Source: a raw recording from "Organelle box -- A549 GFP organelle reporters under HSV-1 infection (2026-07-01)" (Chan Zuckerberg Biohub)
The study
Live A549 human lung adenocarcinoma cells, each well carrying one GFP-tagged organelle marker, are left uninfected or given mCherry-tagged herpes simplex virus 1 (HSV-1) at MOI 3 and imaged on a spinning-disk confocal.

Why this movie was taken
It is one of 16 infected fields for this marker (9 uninfected fields are in well A5), collected to follow organelle reporters with and without virus; it was not chosen for what it shows. Four panels show one field: top left, GFP-G3BP1 (stress-granule marker), a maximum projection that may not span the cells' whole depth; top right, label-free phase, one plane; bottom left, the virus's mCherry, which fills infected cells, one plane; bottom right, Hoechst (DNA), one plane. There are 7 frames, at 0, 3, 6, 9, 12, 15 and 18 h after virus was added; 0.351 µm per pixel. Cells can move, divide or detach unseen between frames. Contrast is fixed, with gamma 0.7 for fluorescence; the brightest parts can saturate. Bleaching, drift and focus are not corrected. Fields of one well may overlap and are not independent replicates.

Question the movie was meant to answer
Do G3BP1 distribution and brightness, cell shape, the viral signal and nuclear DNA change over 18 h after virus is added, and if so when and in which cells?

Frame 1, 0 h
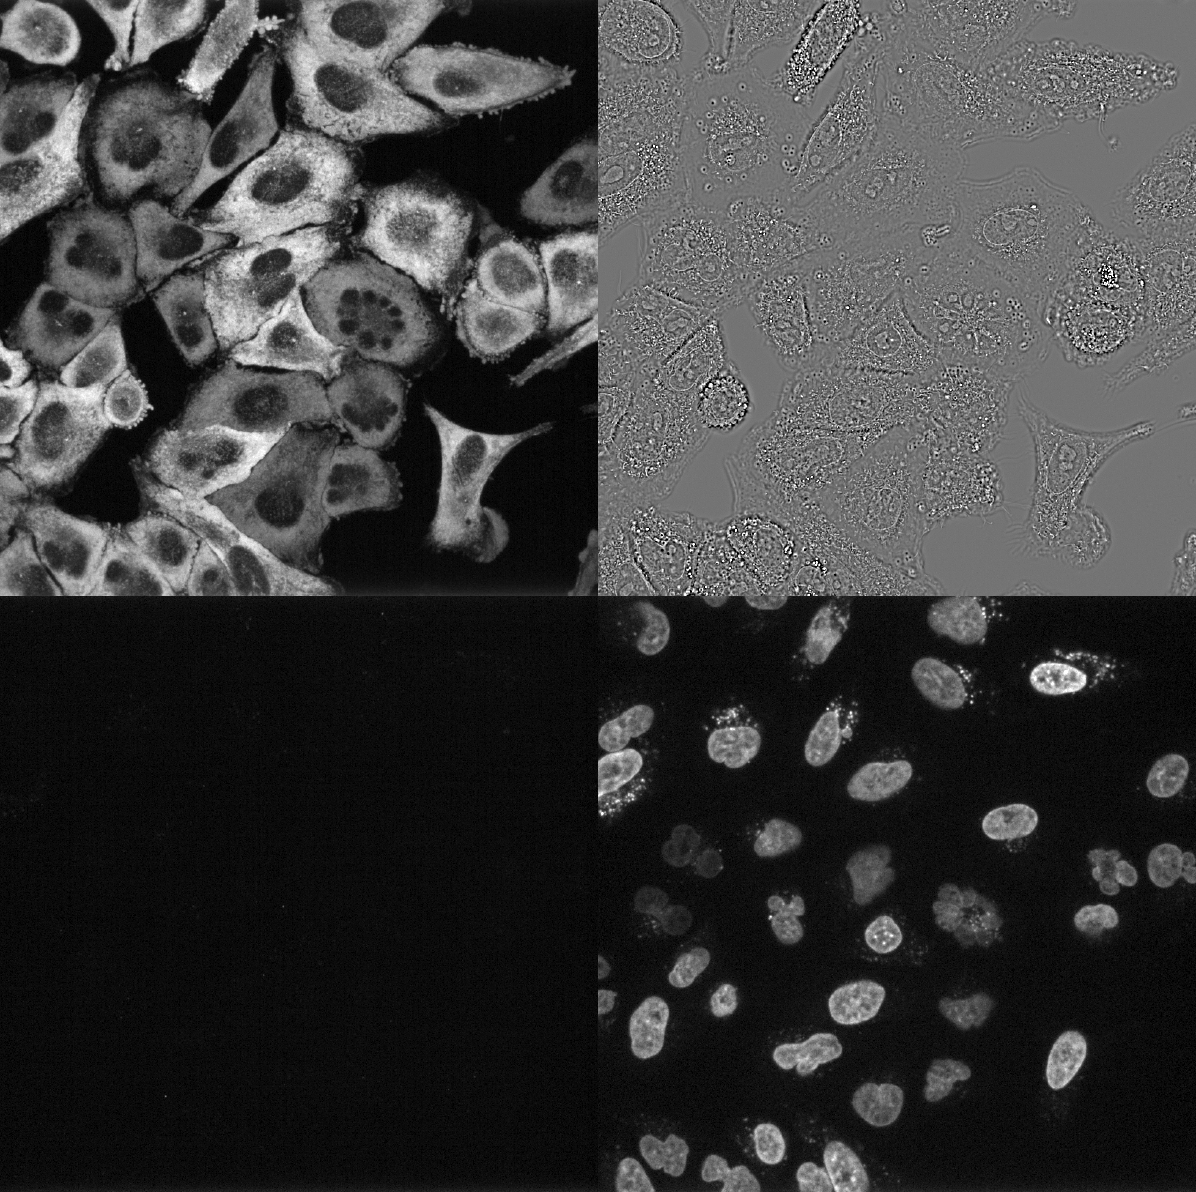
These A549 lung epithelial cells carry GFP-G3BP1, an RNA-binding protein that normally stays dispersed in the cytoplasm. When translation initiation stalls, typically through eIF2α phosphorylation by kinases such as the dsRNA sensor PKR, G3BP1 and untranslated mRNAs condense into stress granules. In other work, HSV-1 delivers its genome to the nucleus, replicates there, and counters this response: ICP34.5 directs eIF2α dephosphorylation, while Us11 and vhs limit PKR activation. The experiment therefore asks whether infected cells form granules or keep G3BP1 dispersed as viral expression rises.

At 0 h the cells are at baseline. G3BP1 fills the cytoplasm and is largely excluded from nuclei, with only a few small puncta in some cells and no widespread large granules. Its level differs greatly between neighbours, probably reflecting unequal reporter expression. Viral mCherry is essentially absent, as expected before viral genes are expressed, so infected cells cannot yet be identified. Most cells are spread and attached in a patchy layer; a few are rounded.

Many nuclei are smooth ovals, but several are lobed or fragmented, including one rosette of lobes, probably from earlier faulty mitoses. Because these precede viral expression, nuclear irregularity alone cannot be read as infection damage. Hoechst puncta beside some nuclei may be dye in lysosomes.

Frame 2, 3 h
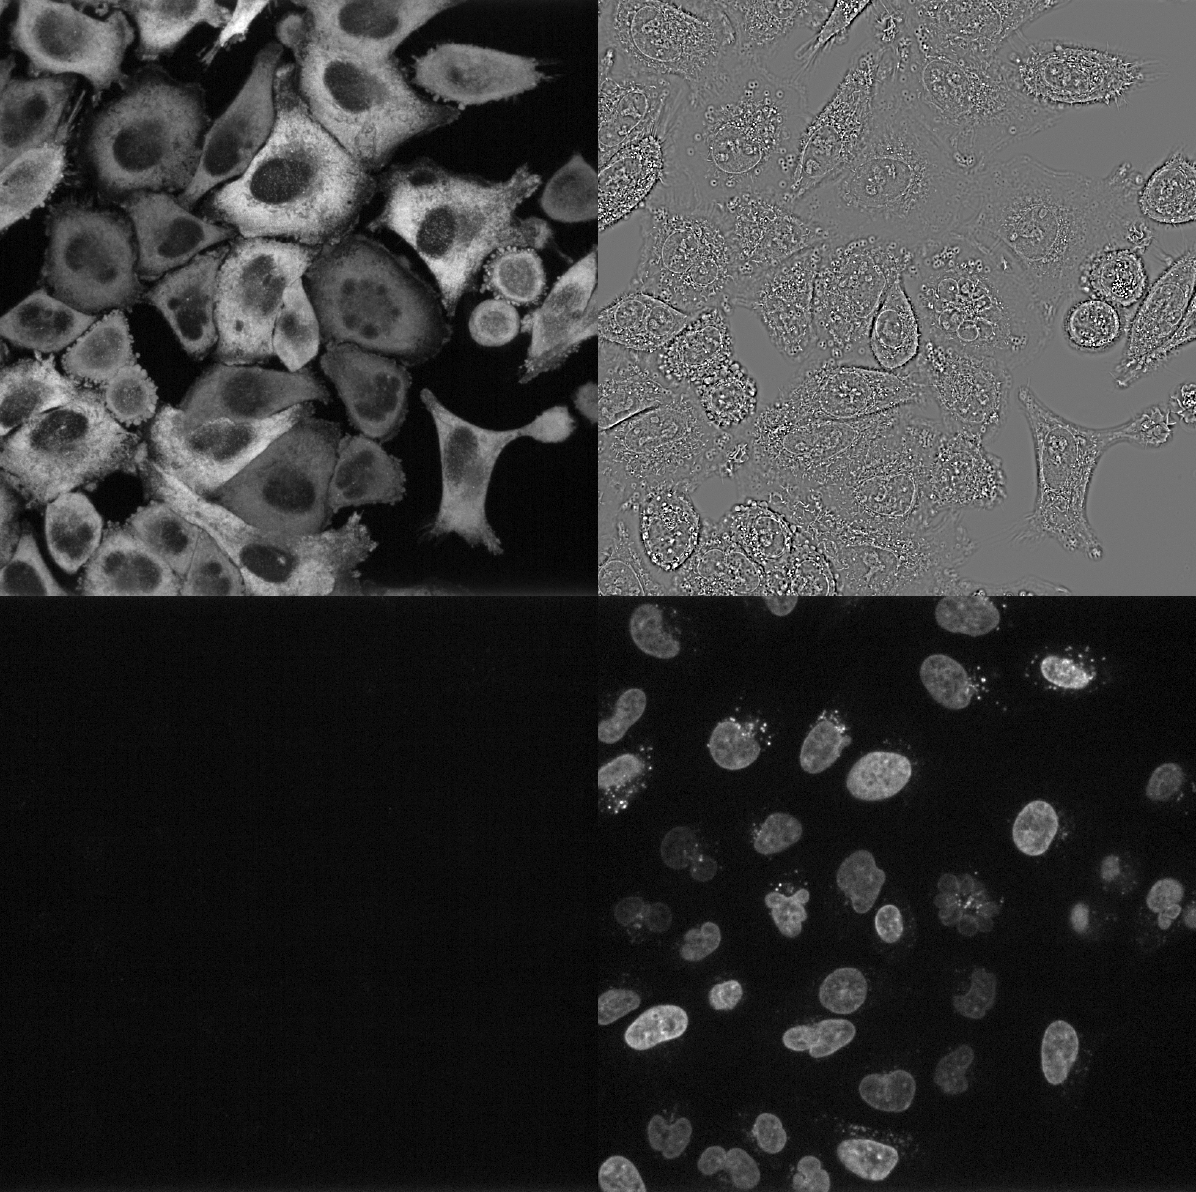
The cells still make protrusions and show neither viral expression nor a stress-granule response, but the culture has already stopped behaving like an unexposed one. Uninfected fields widen their cell cover by about ten percentage points over these three hours; here it stays near 73%. Nuclear Hoechst falls by about a third and cytoplasmic G3BP1 by about a fifth, more than in uninfected wells (about 6–14% and 8%), so entry, viral tegument proteins or another effect of the inoculum may be acting early. Viral mCherry remains at background everywhere, and since HSV-1 begins immediate-early transcription within hours in other work, this frame cannot separate infected from uninfected cells.

G3BP1 stays dispersed through the cytoplasm, with only isolated puncta. Either translation has not been stalled strongly enough to condense G3BP1, or any brief granules formed and dissolved between frames.

A touching pair near the open area has rounded up and separated, and their nuclei now look small and blurred, probably because the cells have lifted out of the Hoechst plane. They were already compact at 0 h and show no mCherry, so loss of adhesion cannot be attributed to virus. The rosette nucleus keeps its lobes, supporting a pre-existing defect.

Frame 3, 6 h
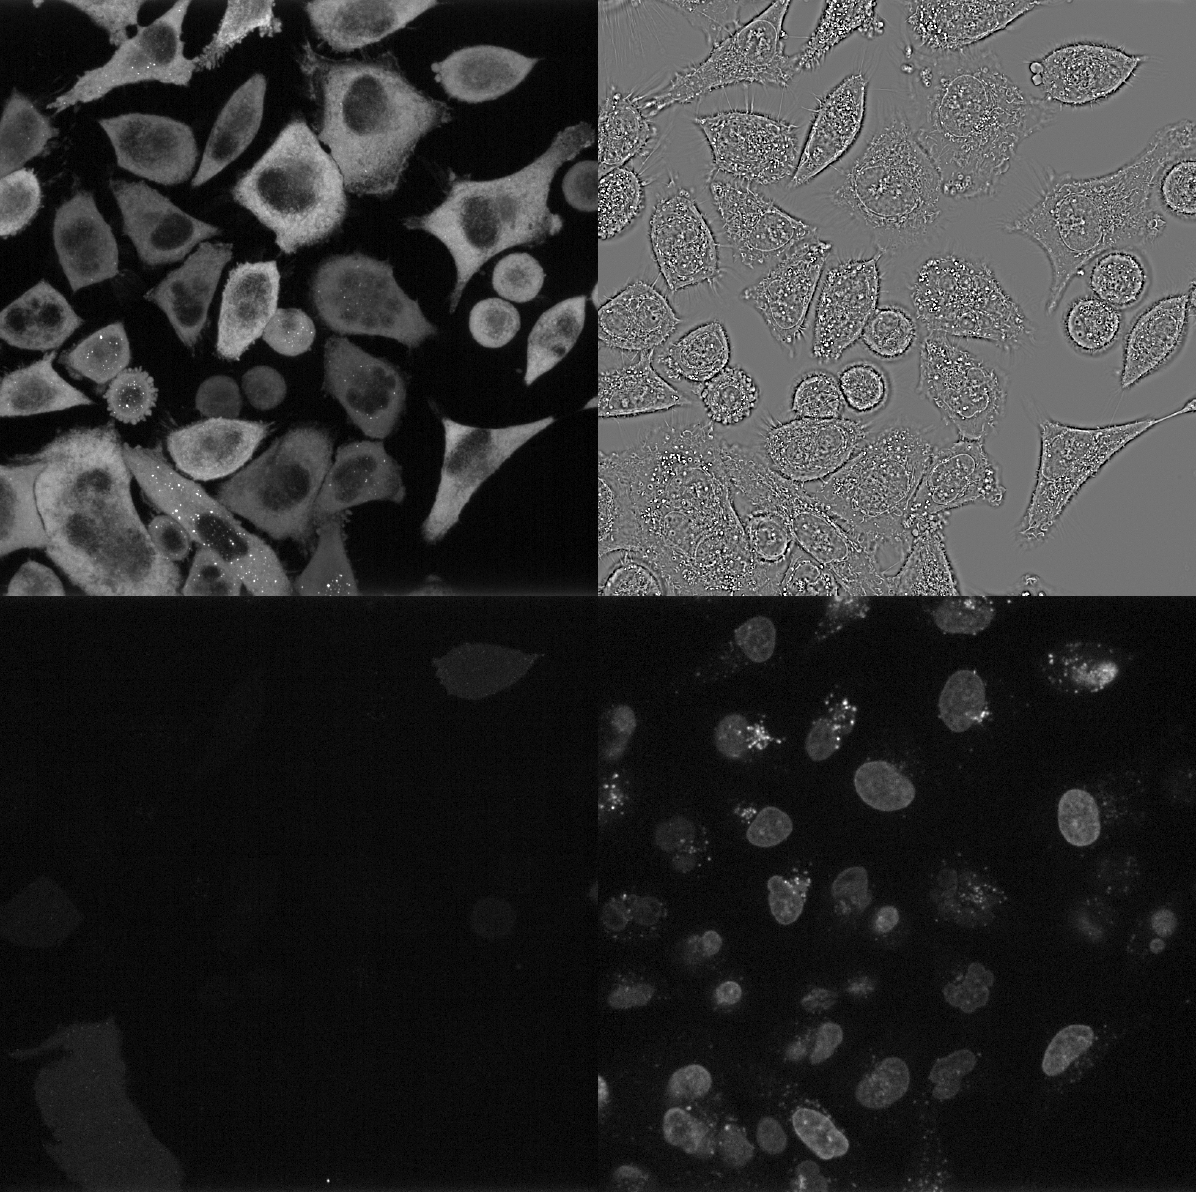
Viral gene expression has become detectable in a few cells, while a different subset is assembling G3BP1 puncta. mCherry fills a broad cell holding about three nuclei and a spindle-shaped cell, and more weakly a binucleate cell and one of the two cells that rounded up by 3 h. These expressers keep G3BP1 dispersed. Bright puncta, probably stress granules, appear instead in cells without clear mCherry: most strikingly an elongated cell beside the broad one, with about 35 puncta where there were almost none at 3 h, and a compact pair near the binucleate cell. Uninfected fields show at most one or two small spots per cell, so exposure to virus probably drives the granules. Virus may be stalling translation before enough mCherry accumulates, while expressing cells may have countered PKR signalling; too few cells express yet to establish the split.

The layer has also lost cohesion: cover drops from 73% to 55% as cells retract, leaving thin fibres, and several round up. Uninfected cells keep spreading over the same interval, so the retraction goes with infection of the culture although most of these cells are still dark. Nuclear Hoechst and G3BP1 dim further.

The broad cell has three nuclei lying close to where three separate neighbours had theirs at 3 h, with G3BP1 and mCherry now even throughout, so virus-driven fusion is likely.

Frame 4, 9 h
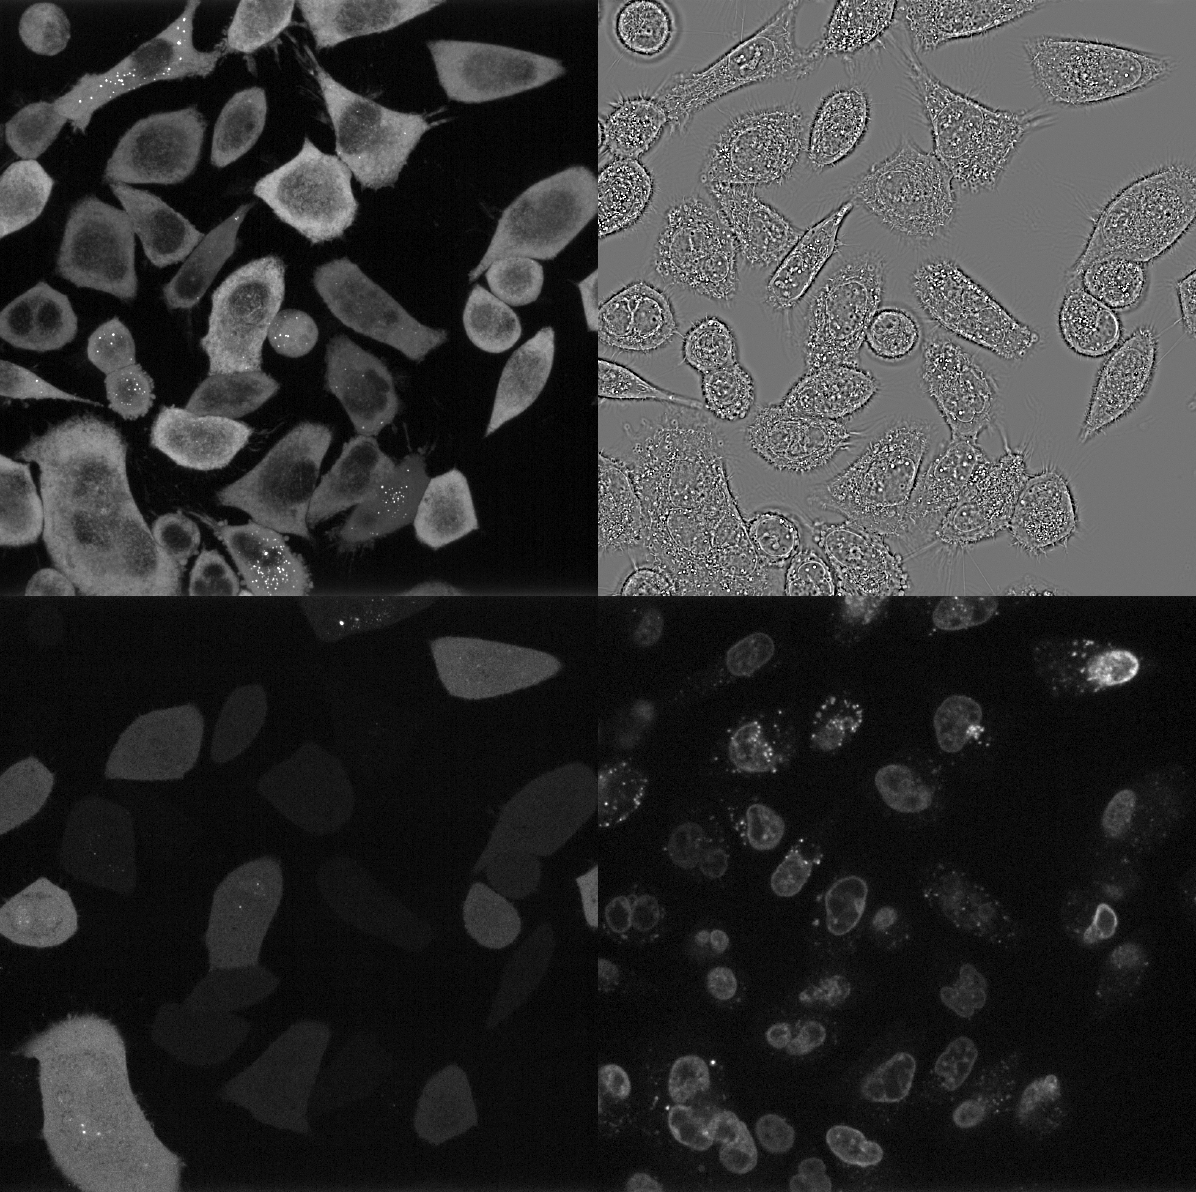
Viral gene expression has spread from a few cells to more than half the field, at very unequal levels, as expected when cells start expressing at different times or receive different genome doses. mCherry is strongest in cells already positive at 6 h, led by the multinucleate cell.

The split from stress granules mostly holds. G3BP1 stays dispersed in clearly mCherry-positive cells, while puncta persist or intensify in dark ones: the elongated cell beside the multinucleate one, now retracted, another elongated cell whose puncta rise from about 9 to 31, a flat G3BP1-poor cell, and the compact pair near the binucleate cell. The other rounded pair, near the open area, carries mCherry and no granules. This fits viral suppression of PKR–eIF2α signalling in expressing cells.

Many nuclei now have a Hoechst rim around a dimmer interior, as when replication compartments push chromatin outward (PMC6832731). Some lie in cells without clear mCherry, including a granulated one, so dark granulated cells may already be infected. The nuclear-to-cytoplasmic G3BP1 ratio has risen from about 0.3 at baseline to 0.7, against a steady 0.2–0.3 in uninfected cells; overlying cytoplasm in thickened cells, seen in projection, could produce part or all of this. Many expressing cells have lost protrusions and become compact and smooth-edged, suggesting cytoskeletal and adhesion changes; the multinucleate cell shows no clear further fusion.

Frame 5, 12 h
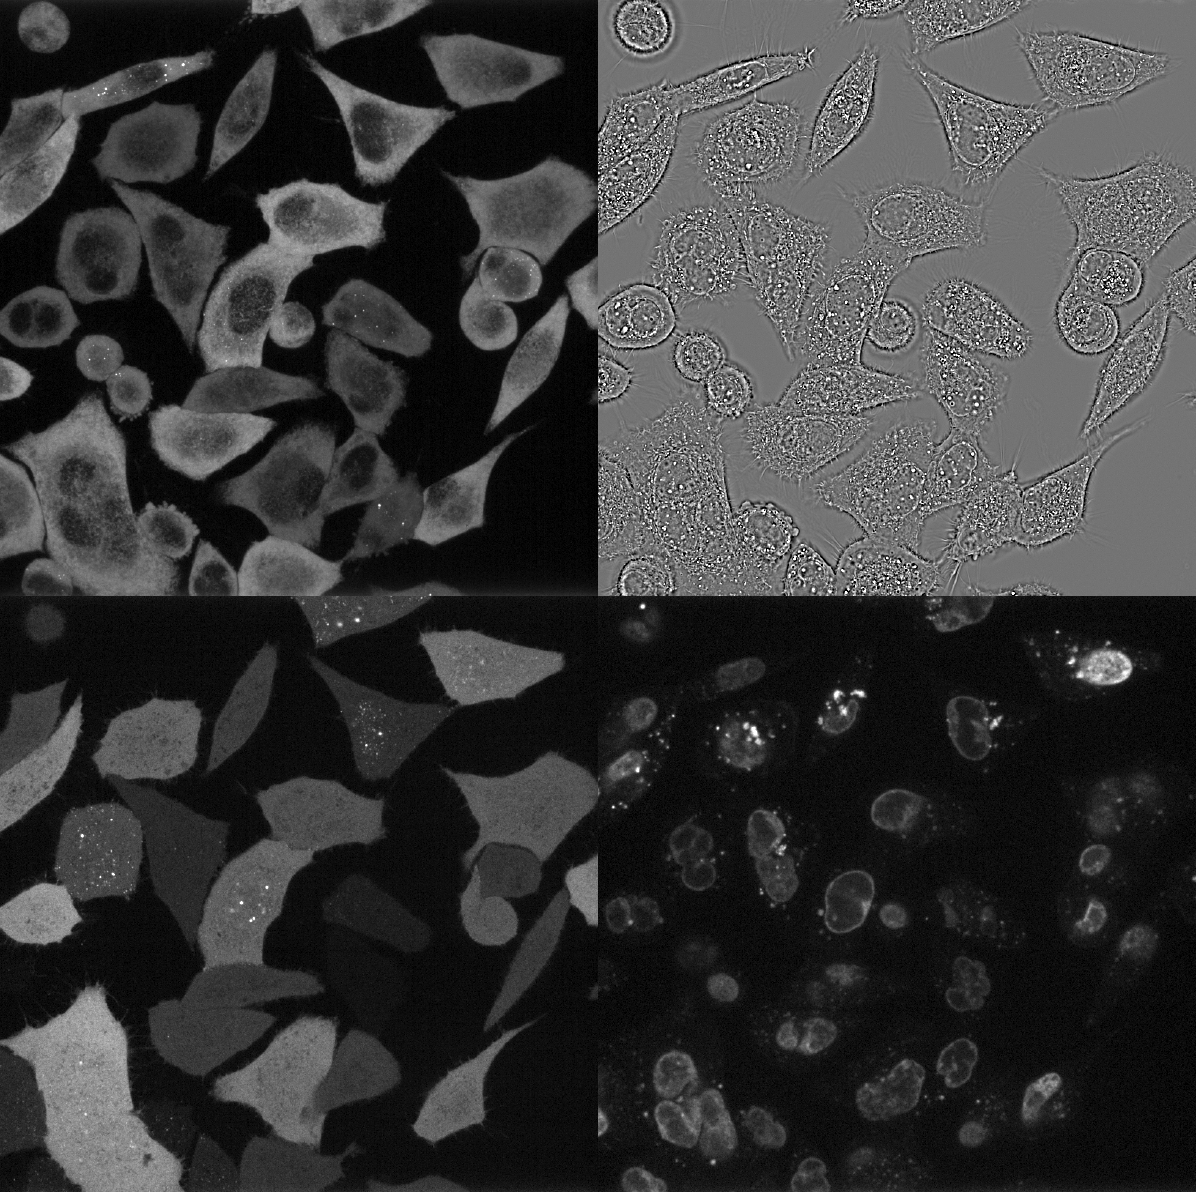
Viral expression has now reached most of the layer, about 31 of 37 cells. Cells positive at 9 h have brightened, and many that were dark then fill with mCherry. Bright mCherry puncta in some cells are probably reporter collected in lysosomes.

A triangular cell with two touching nuclei now stands where two neighbours, one brighter and one dimmer in G3BP1, lay at 9 h. mCherry is even across it and its two ends match in G3BP1, so the pair probably fused, although one cell sliding over the other is possible.

G3BP1 stays dispersed in most expressing cells, but one rounded cell in the compact cluster near the open area gains a ring of puncta while clearly mCherry-positive, so expression does not always prevent condensation. Earlier granules are waning: the heavily granulated cell near the multinucleate one appears to have been replaced by an mCherry-positive, granule-free cell. If it is the same cell, granules preceded expression and the virus then dissolved them, though migration could explain the swap. Puncta also fall in the other elongated cell, the flat G3BP1-poor cell and the compact pair, all still without clear mCherry, so expression cannot be the only route to loss.

Several expressing cells have re-spread and regrown processes, so the compaction at 9 h was partly reversible. The nuclear-to-cytoplasmic G3BP1 ratio eases only to about 0.6, so cell thickness may not explain all of its rise. Some nuclei show a sharper Hoechst rim, consistent with expanding replication compartments.

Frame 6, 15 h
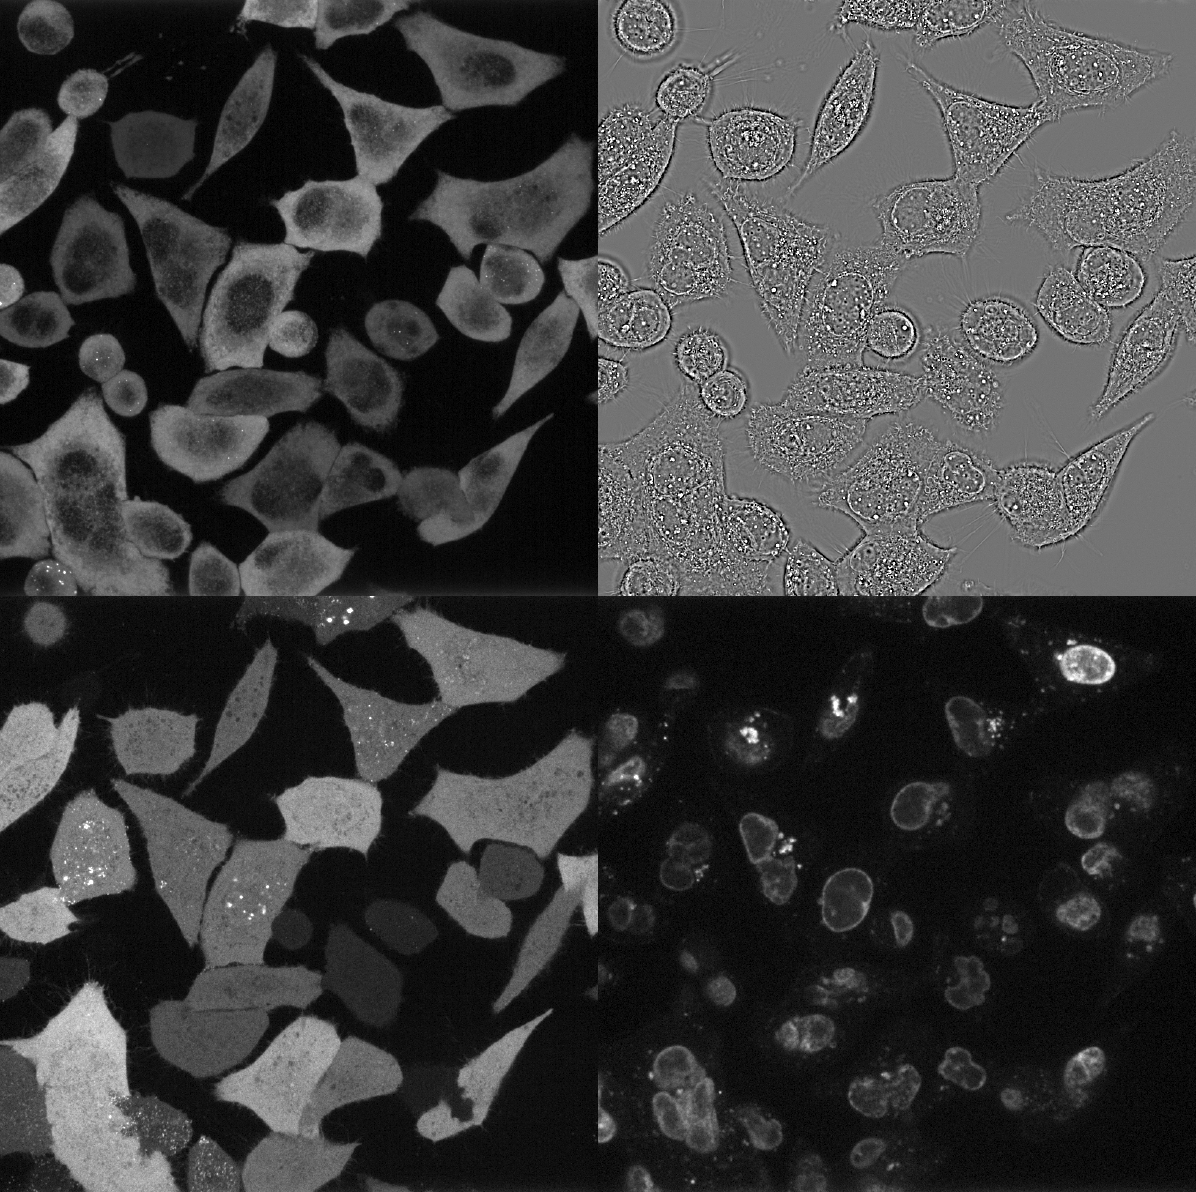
Viral expression is reaching the late cells while the early expressers are showing signs of strain. mCherry has risen in the triangular cell and its neighbours, and a small round cell and two formerly near-dark cells now carry it weakly. The compact pair near the binucleate cell stays without clear mCherry, so those cells may be uninfected, blocked or dying.

G3BP1 stays dispersed at high mCherry, but granules now occur in several weak or moderate expressers: the rounding cell that probably held the rosette nucleus keeps a few puncta, the rounded cell in the cluster near the open area keeps its ring, and bright granules increase in a cell at the lower left edge that is weakly mCherry-positive. Suppression is therefore probably graded with viral expression. The elongated granulated cell has collapsed into a ball trailing retraction fibres, with few granules and barely detectable mCherry; adhesion loss therefore does not require high reporter expression.

One strong expresser next to the narrow spindle cell contracts and loses about half its G3BP1 signal, which becomes flat across cytoplasm and nucleus while its mCherry keeps rising. That points to loss or leakage of G3BP1, or an altered nuclear barrier, rather than a general dimming.

In several expressing cells, mCherry-excluding round spaces have enlarged, probably vacuoles. Bright mCherry puncta accumulate in others. Rimmed nuclei persist without widespread fragmentation, giving no sign of mass apoptosis.

